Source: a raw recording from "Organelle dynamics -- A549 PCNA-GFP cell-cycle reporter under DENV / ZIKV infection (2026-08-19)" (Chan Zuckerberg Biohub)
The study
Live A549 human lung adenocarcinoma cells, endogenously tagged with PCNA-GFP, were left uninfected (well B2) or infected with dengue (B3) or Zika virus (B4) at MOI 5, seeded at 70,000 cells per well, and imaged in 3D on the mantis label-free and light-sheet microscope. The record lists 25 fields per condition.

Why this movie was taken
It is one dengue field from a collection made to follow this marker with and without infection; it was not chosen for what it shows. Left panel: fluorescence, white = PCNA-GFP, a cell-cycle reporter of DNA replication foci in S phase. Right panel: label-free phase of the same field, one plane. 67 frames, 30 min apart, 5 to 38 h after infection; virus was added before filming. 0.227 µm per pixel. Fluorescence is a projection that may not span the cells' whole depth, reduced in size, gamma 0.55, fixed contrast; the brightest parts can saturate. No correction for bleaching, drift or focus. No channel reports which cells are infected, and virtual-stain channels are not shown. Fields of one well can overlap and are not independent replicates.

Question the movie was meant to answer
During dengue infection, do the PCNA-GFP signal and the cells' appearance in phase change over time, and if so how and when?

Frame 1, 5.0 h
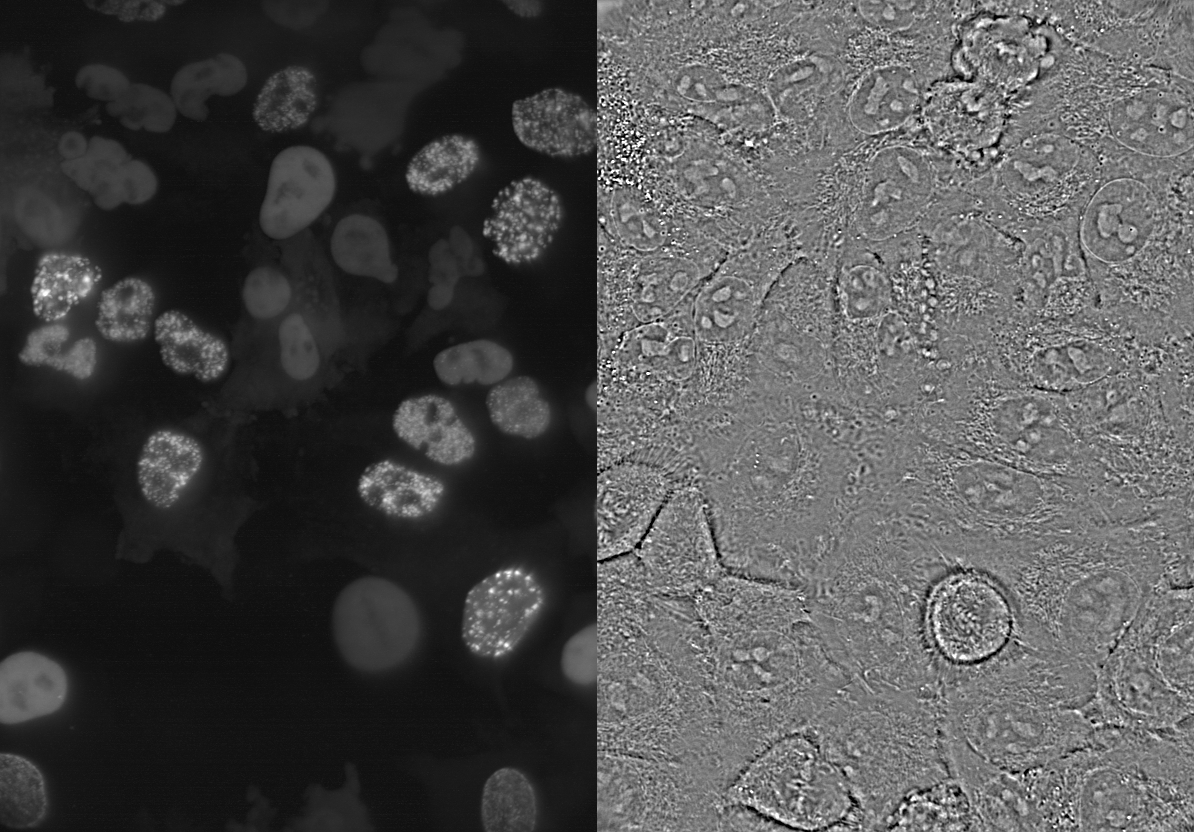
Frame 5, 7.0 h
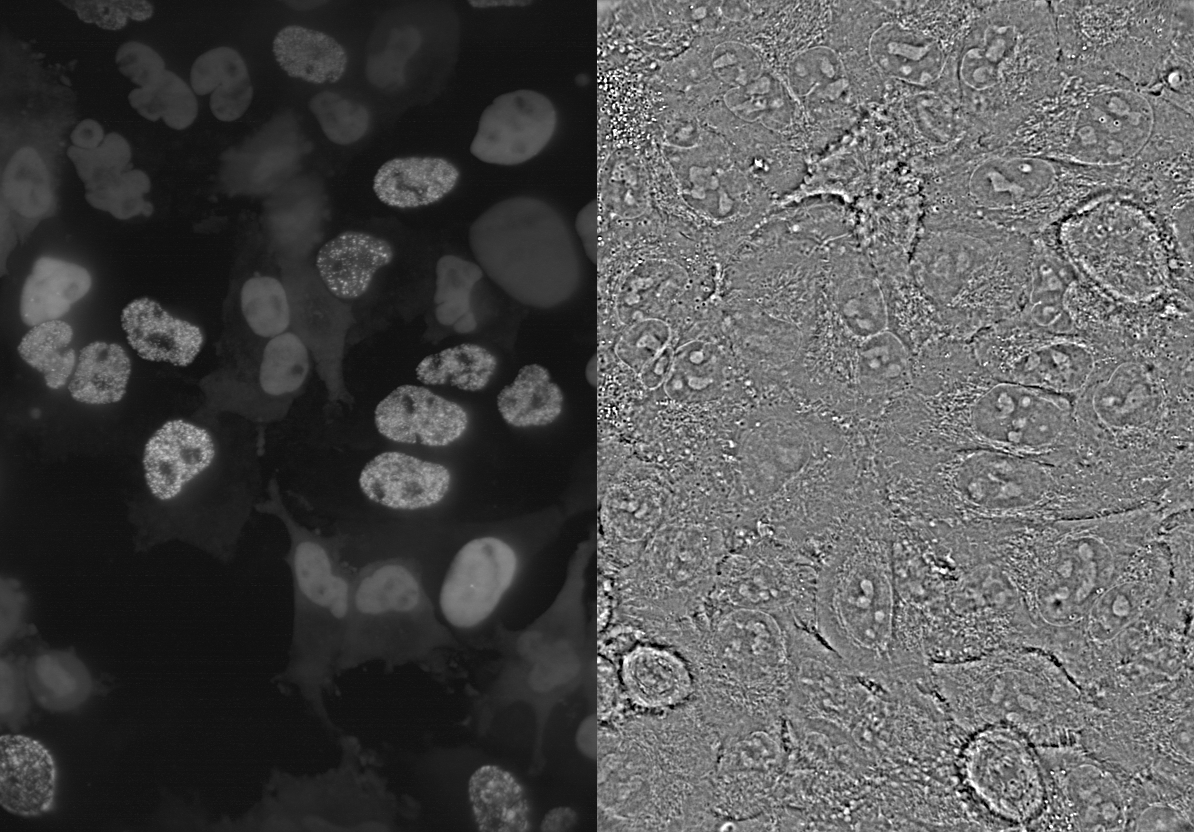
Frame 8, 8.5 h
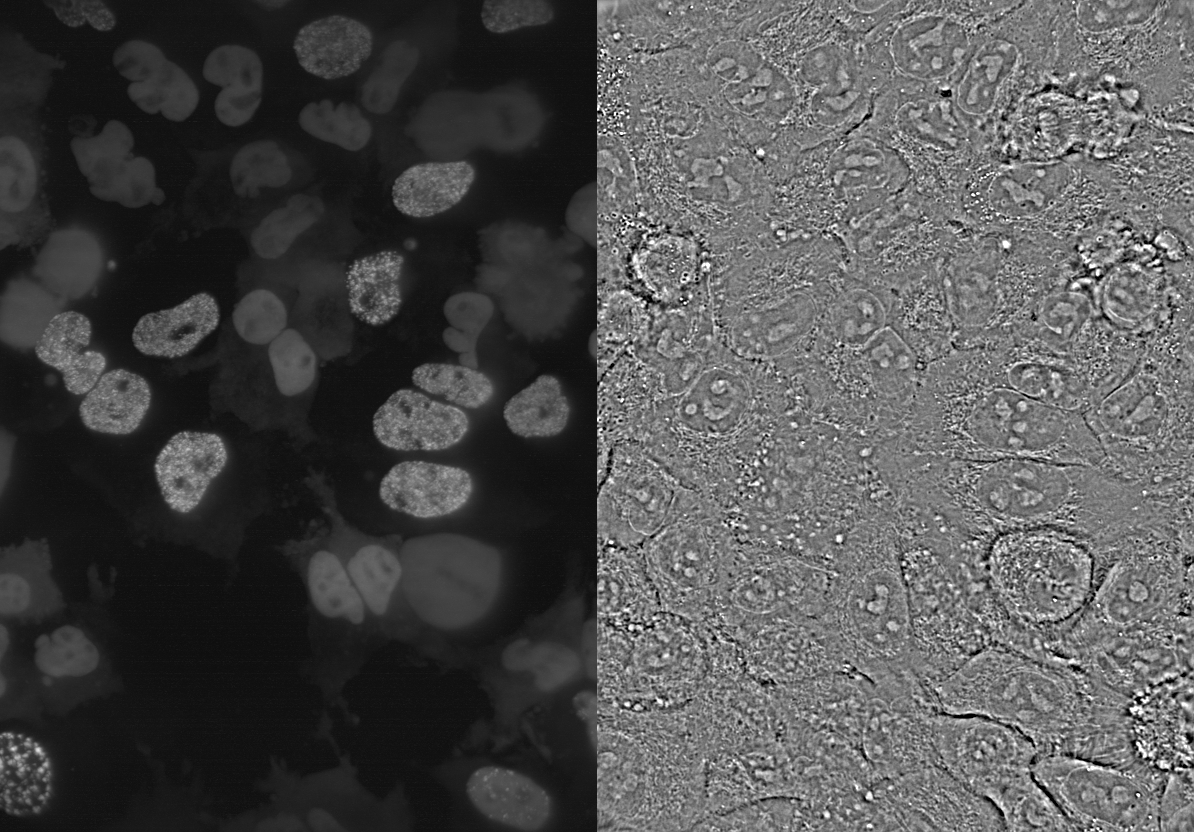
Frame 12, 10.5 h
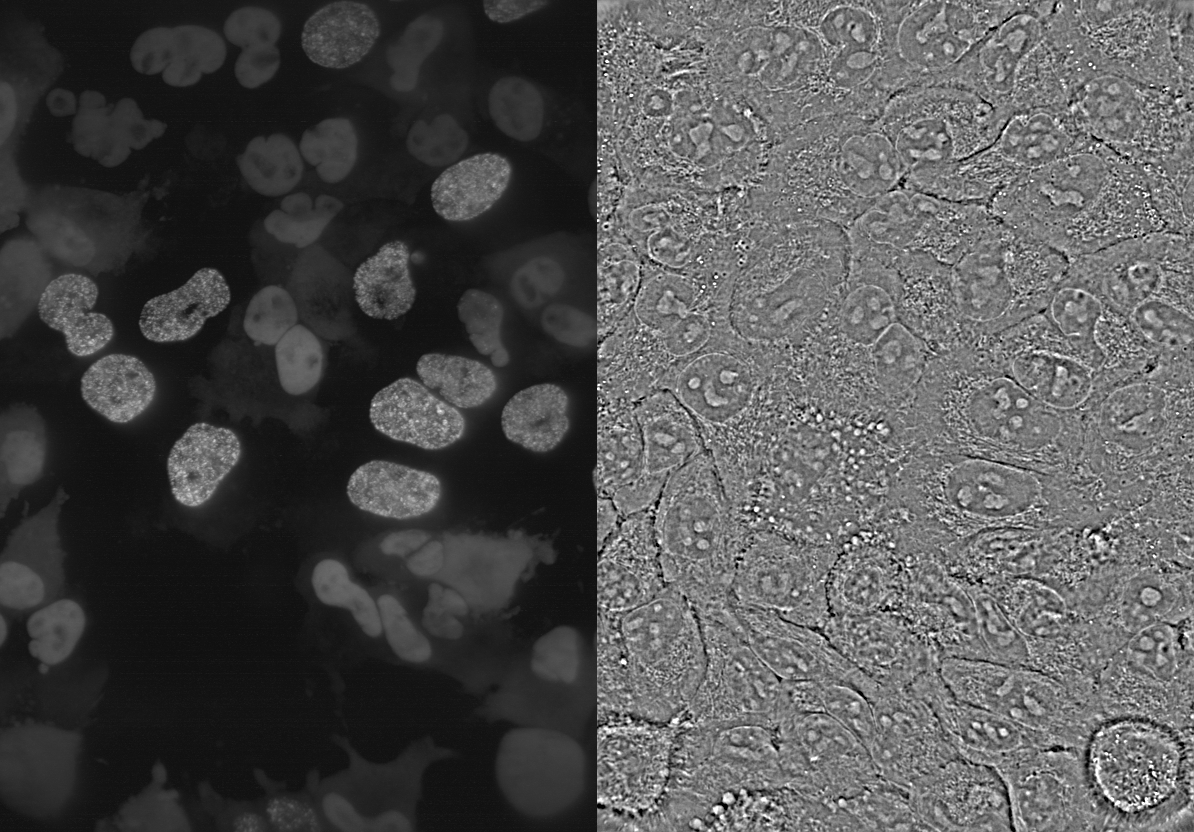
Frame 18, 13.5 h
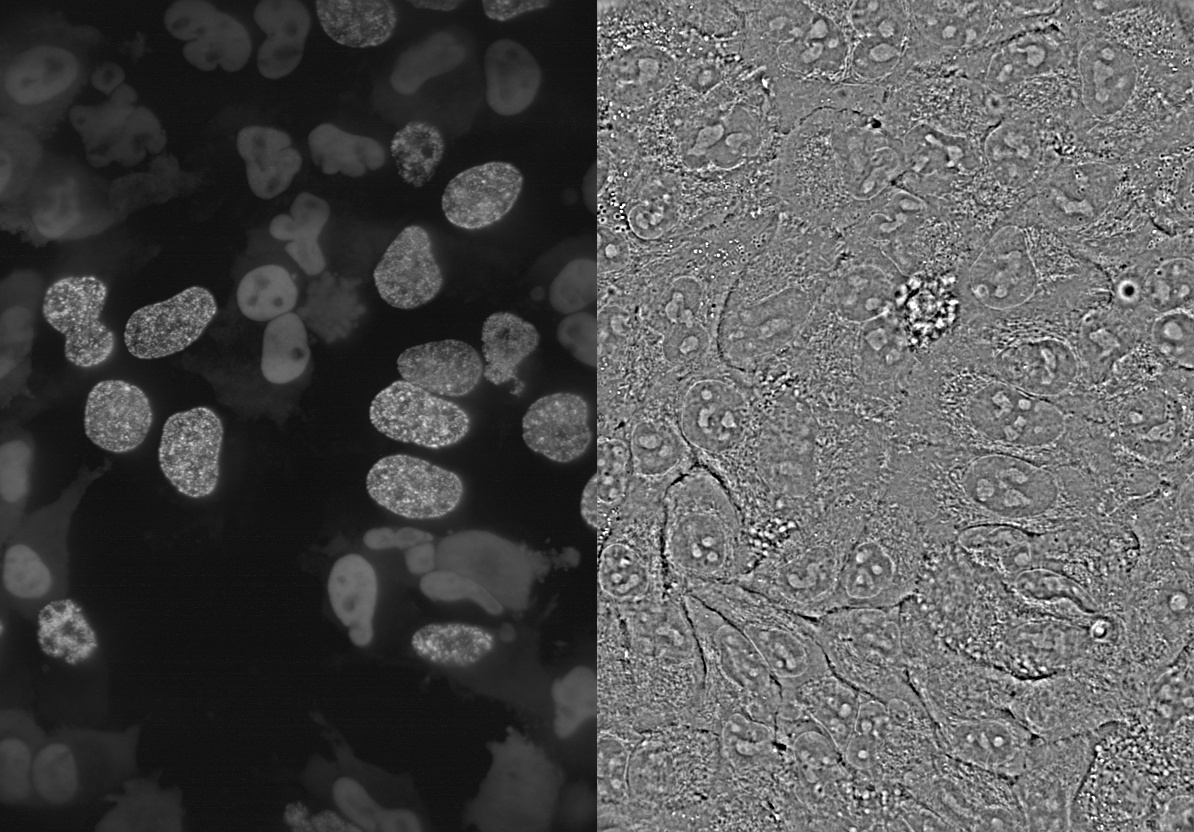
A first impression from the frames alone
Visible G2 lengthens with time after infection, from about 1 to 3 h to 3 to 7 h, and then some cells never divide. Seen: nuclei that lose their foci before about 10 h round up roughly 1 to 3 h later. Those finishing at 17, 19, 21.5 and 29 h round up about 3, 7, 4.5 and 3 h later. Three that finish between 19 and 23.5 h are still undivided when they die near 37.5 h or when filming ends. Inference: a G2 delay may build up with infection, stress or light dose. The notes give individual values but do not plot them against time of S exit. The trend is not monotonic, the sample is small, late exits are censored, and the reported uninfected range (about 2.5 to 9 h) overlaps.

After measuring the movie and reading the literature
Late dengue-well cells divide later, but not abnormally
In three fields of one dengue-treated well, cells that finished copying their DNA later took longer to divide or died undivided, but those that divided were no slower than cells in the uninfected well, so a delay caused by dengue is not shown.

A cell that finishes copying its DNA loses its bright PCNA foci, keeps a smooth nucleus through G2, then rounds up as the nuclear envelope breaks. The first reader saw this gap grow with time in a dengue field, with some late cells never dividing.

The test most needed by an infection delay went against it. Late dengue cells that divided (9, median 3 h) were not slower than late uninfected ones (18; p=0.62), nor was the difference clear with censoring (p=0.19). Density matching, an infection marker, replicate wells and a no-light control could not be tested.

The observation itself holds. In the main field, five exits before 10 h divided after 1 to 2 h; four at 16.5 to 29 h took 3 to 7.5 h. Three cells leaving S at 19 to 23.5 h stayed undivided: two died at 37.5 h and one was intact at the end. An automatic measure matched 40 of the 41 mitotic entries rechecked, of 56 scored.

Over three dengue fields and 44 exits, 17 of 17 cells leaving S before 11 h divided (median 1.5 h), against 9 of 19 after 17.5 h, where 5 died and 5 were censored. The hazard of mitosis falls to 0.37 per 10 h of later exit (p=0.0013), and to 0.47 without the main field (p=0.018). But the trend is unresolved among exits from 12 h on (p=0.30), and absent among divided cells of field 0041. The p values treat cells as independent, and the fields may overlap.

Three uninfected fields (26 exits) show no trend, but only five exits are early. Their gap is already long, median 4 h, and one cell was undivided for at least 10 h. What differs is mainly the dengue well's short start. Its fields are more crowded (28-44 against 9-18 nuclei per frame early), so a difference between two single wells may suffice.

Failure to divide could fit infection better: for exits at 17.5-31 h, 7 of 13 dengue cells divided within 7.5 h against 12 of 13 evaluable uninfected cells, p=0.073. Four of the six failures are in main and none in 0008.

The partial-depth projection could hide late foci and lengthen some gaps; this was not testable, but cannot readily create the rounding or dispersal that ends them.

The nearest paper opened is a proteome of dengue-2-infected A549 cells with less cyclin B1, PLK1 and Aurora A. The live single-cell timing is new to my searches; its link to dengue is inference, at about 22%.

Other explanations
1. Dengue-dependent G2 delay or arrest (22%). For: pooled trend differs from uninfected (interaction p=0.02, cells treated as independent); bulk proteome of infected A549 shows less cyclin B1, PLK1, Aurora A. Against: null late comparison; long non-dividers only in main; one well per condition; one uninfected cell also undivided for at least 10 h.
2. Light dose or film time alone (about 10%). For: a no-light control is missing. Against: no lengthening in uninfected fields (HR 0.96), though 0.52-1.77 does not exclude a modest effect.
3. Measurement or selection (about 13%). Censoring: early exits have full follow-up and the trend survives survival analysis. Projection: a partial-depth projection could miss late foci and set S exit too early, lengthening the gap; the 3D stack is not available, so this is untested, though the projection is of the same kind in both wells and NEB is scored from whole-nucleus dispersal. Cells lacking a bright late-S stage were excluded; this could bias the death counts.
4. Non-dividers are merely dying cells: plausible for the deaths within 3-4.5 h; less so for three cells that kept intact nuclei for 14.5-18.5 h.

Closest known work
NEAREST, PMC3966871 (opened at passages): same cell line, DENV-2, MOI 5, 28 h; CCNB1 0.48, AURKA 0.42, PLK1 0.36, and a suggested block at G2/M or within M. Differs: bulk protein, no live timing. It reports that earlier work on dengue and the cell cycle is sparse and differs by cell type. Left as new: single-cell times from S exit to NEB in a dengue well, without proof of cause.
PMC11962124 (opened): PLK1 inhibition delays mitotic entry very variably, some cells never entering; drug, not virus.
PMC3899331 (opened): live G2 arrest and apoptosis with HIV Vpr in HeLa/Fucci2.
PMC5464964 (opened): endogenous PCNA used to score S/G2 and NEB; no infection.
PMC6219034 (abstract only): PRRSV G2/M arrest, bulk assays.

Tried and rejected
The automatic event list gave many false exits (mid-S dimming, merged nuclei), so only exits with a bright late-S stage were scored. Excluded for that reason: several dengue nuclei that lost weak foci and died (main tracks 6, 16, 61, 63; 0041 tracks 1, 34), two in 0008 that stayed smooth for hours (tracks 13, 14), main track 29 (weak foci, film ends), and one uninfected nucleus that died right after losing foci (0039 track 44). So uninfected cells do die occasionally; the zero deaths apply only to scored exits. Edge nuclei were dropped, including a possible 1 h uninfected case (0098 track 57) and a roughly 2.5 h dengue case (0008 track 3). Duplicate tracks were merged by eye. Removing the three long cells (HR 0.41), all deaths (0.41) or main (0.47) did not remove the trend; taking divided cells outside main left it unresolved (p=0.15; early against late p=0.065). Dengue and Zika cell-cycle searches found nothing closer.

